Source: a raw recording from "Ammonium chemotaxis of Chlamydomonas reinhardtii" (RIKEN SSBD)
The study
Petri dish assays of how the swimming green alga responds to ammonium, in wild-type strains, motility, phototaxis and ammonium-transport mutants, and AGG1 transgenic lines. Dishes were photographed at nominally 0, 3, 6, 12 and 24 h.

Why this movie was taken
It is one of several recordings of CC-124, a laboratory wild type carrying agg1-. Three dishes in one row are seen from above in colour. Under the published protocol, cells at 10^6 per ml lie in ammonium-free liquid about 2 mm deep under even white light, between two 20 mm agarose blocks (top and bottom), one with 21 mM NH4Cl and one with none, so a gradient forms by diffusion. Which block holds ammonium is not marked, and any difference between dishes is unrecorded. Green is the algae's own pigment and reflects local density, from movement or growth; single cells are not resolved. Ten frames lie on a 3 h grid: frames 1, 2, 3, 5 and 10 are photos at 0.0 (setup), 3.0, 6.4, 11.9 and 27.7 h; the others are black. Scale is about 300 µm/pixel (estimated). Dishes were cropped, centred, rescaled and tiled; small shifts remain, and exposure, tint and glare vary.

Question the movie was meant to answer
Does the distribution of CC-124 cells change over about a day between the two blocks, and if so, how?

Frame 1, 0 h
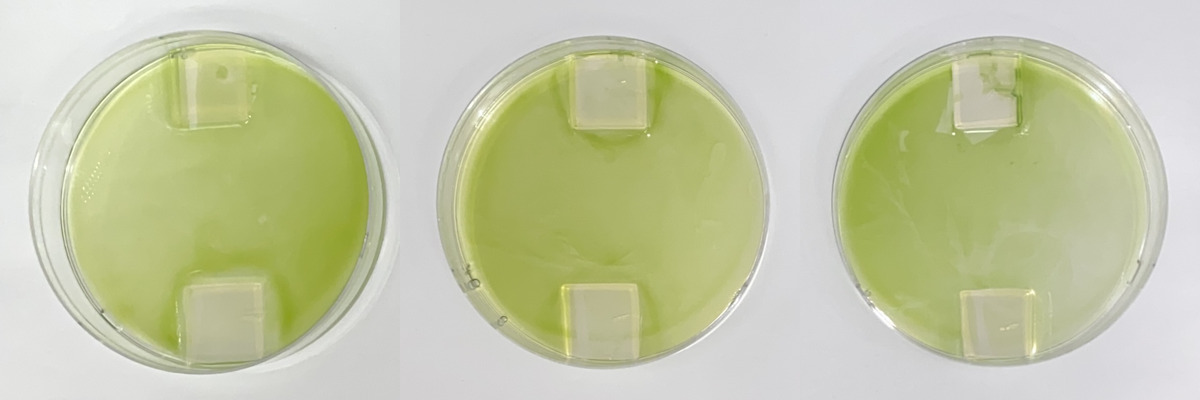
Each dish holds a suspension of *Chlamydomonas*, a unicellular alga whose two flagella pull it forward at roughly 100 µm/s. Its single chloroplast carries the chlorophyll that makes local cell density visible here. Ammonium is its preferred nitrogen source, taken up through AMT transporters and assimilated into glutamine. In other work, vegetative cells swim toward ammonium and lose this response as nitrogen starvation turns them into gametes. An eyespot with channelrhodopsins also steers swimming by light, and the agg1- background of CC-124 is associated with negative phototaxis, so the even illumination is meant to keep light from dictating direction.

One block per dish should now begin leaking ammonium. Small ions diffuse only about 2 cm in a day, so the gradient should build over hours, while cells could cross the gap in minutes to tens of minutes if they swam straight.

At setup, the population occupies the whole liquid, and the agarose blocks are largely cell-free. No dish shows a consistent preference for one block. Density looks uneven from side to side, most clearly in the third dish, probably from pouring and block placement, with glare exaggerating the pale areas. This is the baseline: later accumulation must exceed this unevenness and follow the axis between the blocks.

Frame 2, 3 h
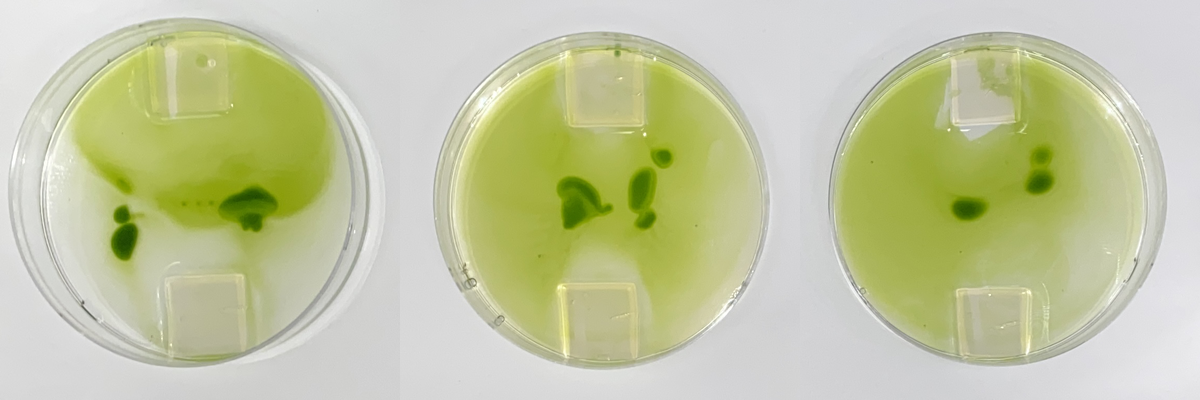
Within three hours the cells have swum out of some regions and packed into others. In all three dishes, very dense patches now lie in open liquid between the blocks, touching neither. They form two groups flanking the axis between the blocks, roughly 2 cm apart in the second and third dishes and nearly 4 cm in the first, with the same flank's group nearer the lower block each time. This is too fast for growth, since *Chlamydomonas* needs many hours to double and the liquid began without ammonium.

The first dish is most polarised: cells have largely left the lower half, stranding one patch group in cleared liquid, and fill the upper half behind a sharp front, with faint streams running from the patches toward the lower block. The other two keep a broad suspension around their patches. The second is paler in front of both blocks; the third is paler below its upper block and on the lower flank that was already pale at setup.

The tail of an ammonium gradient could already reach these distances, and the shared paired layout suggests that the blocks, or a light field common to the dishes, help decide where cells gather. Self-organisation probably contributes to the packing: mutual shading in negatively phototactic cells, or bioconvection, which has been seen in *Chlamydomonas* suspensions of similar density under overhead light (PMC4823988) and which the row of small spots in the first dish resembles. Clearance by the lower block could mean attraction away from it or repulsion by it; consistent attraction to one block is not yet shown.

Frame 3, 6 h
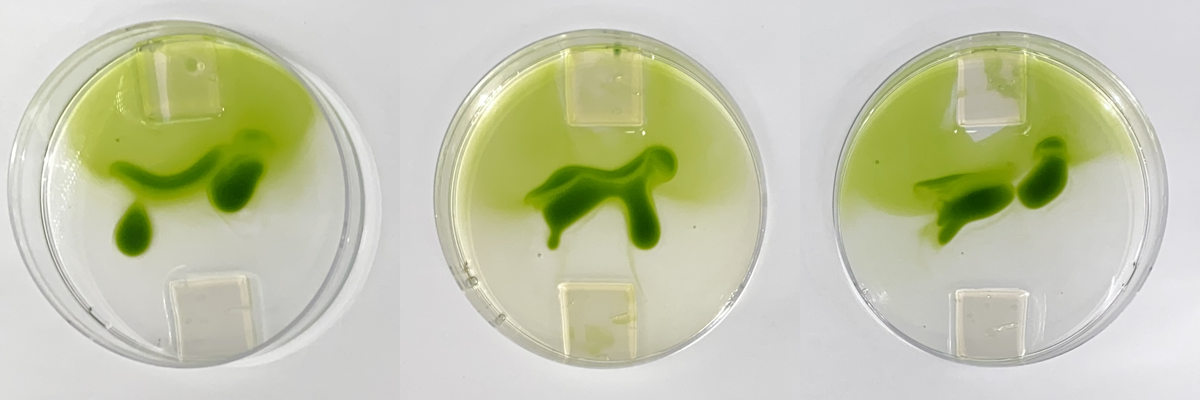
All three populations have now polarised the same way: cells have almost emptied the liquid around the lower block, while a moderately dense suspension remains around the upper one. This makes the first dish look like an early version of a shared response, so random self-organisation alone is a weaker explanation. A gradient from one block is a good candidate, although uneven light or tilt shared by the dishes could also align them.

The cells cleared from the lower half have probably fed the dense patches, which have grown and, in the second dish, joined. In the first dish, a continuous arc now occupies the region of the small spots, and the front has retreated toward the upper block. The patches still sit near mid-dish, at or just beyond the edge of the suspension, so self-shading or bioconvection may still hold cells together there.

The bias favours the upper side, but cells have not packed against that block. Attraction to it and avoidance of the lower one remain indistinguishable.

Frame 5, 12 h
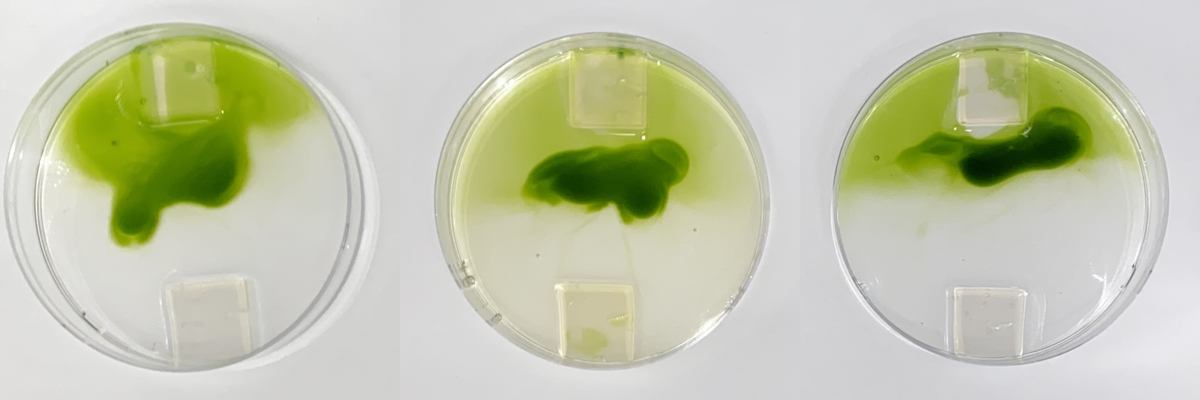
Each dish now holds one large, dense mass: the first and third dishes' separate patches have fused, as the second's had already, and all three masses have shifted toward the upper block. The second dish's downward arms have shortened, the first dish's isolated patch has joined the main mass as a trailing lobe, and in the third dish the mass reaches the liquid just below the upper block. The lower half stays nearly empty.

The mass in the third dish moved a little over a centimetre in about 5.5 h, roughly 2 mm per hour, and the other two about half a centimetre, far slower than a single cell swims. This suggests that cells keep swimming within the crowd while a weak directional bias, probably from a spreading gradient, moves the whole population. Self-shading or bioconvection may keep it compact.

The shared shift strengthens the case for attraction to ammonium from the upper block, but repulsion from below or a common light bias would look alike. Greener liquid around the upper block, clearest in the first dish and absent in the second, could reflect further arrivals, early growth or changed exposure.

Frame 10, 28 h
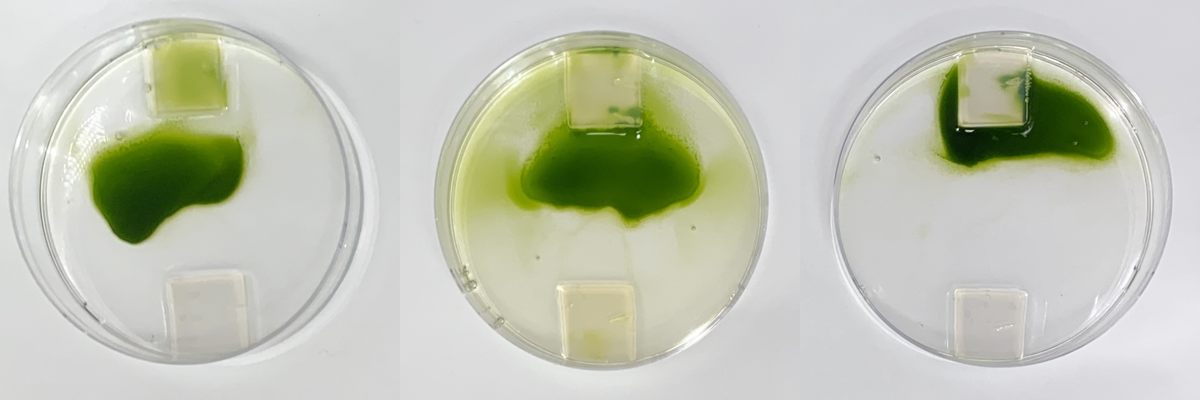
The cells that were still dispersed around the upper block have now largely joined the dense masses, leaving even the far rim clear in the first and third dishes; the second keeps a thin suspension. Simple repulsion from the lower block should have left cells along that rim, so attraction inward, to the upper block, the crowd or both, fits better.

Only the third dish's mass has advanced as a whole, by roughly another 7 mm, and it now wraps three sides of the upper block. The second's has spread up to its block while its trailing edge stayed in place. The first dish's mass has stalled short of its block, with no advance of its trailing edge, and has become more compact. The block area there stays green although the liquid around it has cleared, so some cells probably lie over or beneath the agarose, cut off from the crowd.

The masses are broader and still dark, so division fed by ammonium may have added cells over these 16 h, although recruitment of dispersed cells alone could enlarge them. Some cells have probably settled or adhered, as the speckled block-side margins of the first and second dishes' masses suggest.

CC-124 therefore remains redistributed to the upper block's side in all three dishes. This is consistent with ammonium chemotaxis, but the unmarked source and possible shared light bias leave it unproven.

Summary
*Chlamydomonas* cells swim with two flagella and can bias their swimming toward ammonium, their preferred nitrogen source, while light and crowding also steer them. At 0 h the cells filled the liquid, somewhat unevenly. By 3 h, too soon for growth to explain it, they had gathered into dense patches in open liquid on both flanks of the axis between the blocks, and the first dish had largely cleared its lower half. By 6 h all three populations had left the liquid around the lower block, while dispersed cells remained around the upper one. By 12 h each dish held one fused mass, shifted toward the upper block by about half a centimetre in two dishes and just over a centimetre in the third. By 28 h most remaining dispersed cells had disappeared from the liquid, probably into the masses. The third dish's mass had advanced further and wrapped the upper block, and the second's had spread up to it, but the first's stalled short. A diffusing gradient probably set the direction, while self-shading or bioconvection may have kept the crowds compact. Division may have added cells late.

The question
Yes, the distribution changes: CC-124 cells go from filling the dish to a dense mass on the upper block's side in all three dishes. Frame 2 (3 h) shows patches forming, frame 3 (6 h) the shared bias, frame 5 (12 h) fusion and shift, and frame 10 (28 h) the final masses, two of them touching the upper block. The movie answers how the distribution changes clearly, but why only partly. In two other recordings of CC-124, the early patches in all six dishes with blocks lay nearer the lower block, so the favoured end is not fixed between recordings. Block-free dishes photographed with them also gathered at the lower rim; their treatment is unrecorded, but they show that CC-124 can pack to one side without any block. Attraction to ammonium fits the present movie best, but the source is unmarked, and a light bias or tilt shared by the dishes could give the same direction. Dishes with two blank blocks and swapped block positions, under the same light, would separate these.

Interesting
1. Cells formed dense patches in open liquid by 3 h, as two groups flanking the axis between the blocks in every dish. Paired patches also formed early in most block dishes of the other CC-124 recordings, whereas block-free dishes formed a single patch at the rim. The blocks, or the lighting of that assay, may therefore shape where cells gather, with self-shading or bioconvection packing them. Moderately sure. Test: dishes with two blank blocks, in darkness or dim red light, and with phototaxis mutants, some of which keep normal ammonium chemotaxis (PMC11621555).

2. Dense masses and a dispersed suspension coexisted from 3 to 12 h, and most dispersed cells had gone by 28 h. Cells may differ in responsiveness, perhaps with nitrogen state, or may join only when the gradient or crowd reaches them. Unsure. Test: sample both groups for motility, ammonium response and gamete markers, and track labelled cells.

3. The first dish's mass stalled short of its block between 12 and 28 h, while the block area, gradually greening since setup, stayed green as the liquid around it cleared. Cells may prefer an intermediate concentration, may have settled, or a subgroup may be held over or under the agarose and divide there. Unsure. Test: measure ammonium along the axis, and count and image cells on both block faces.

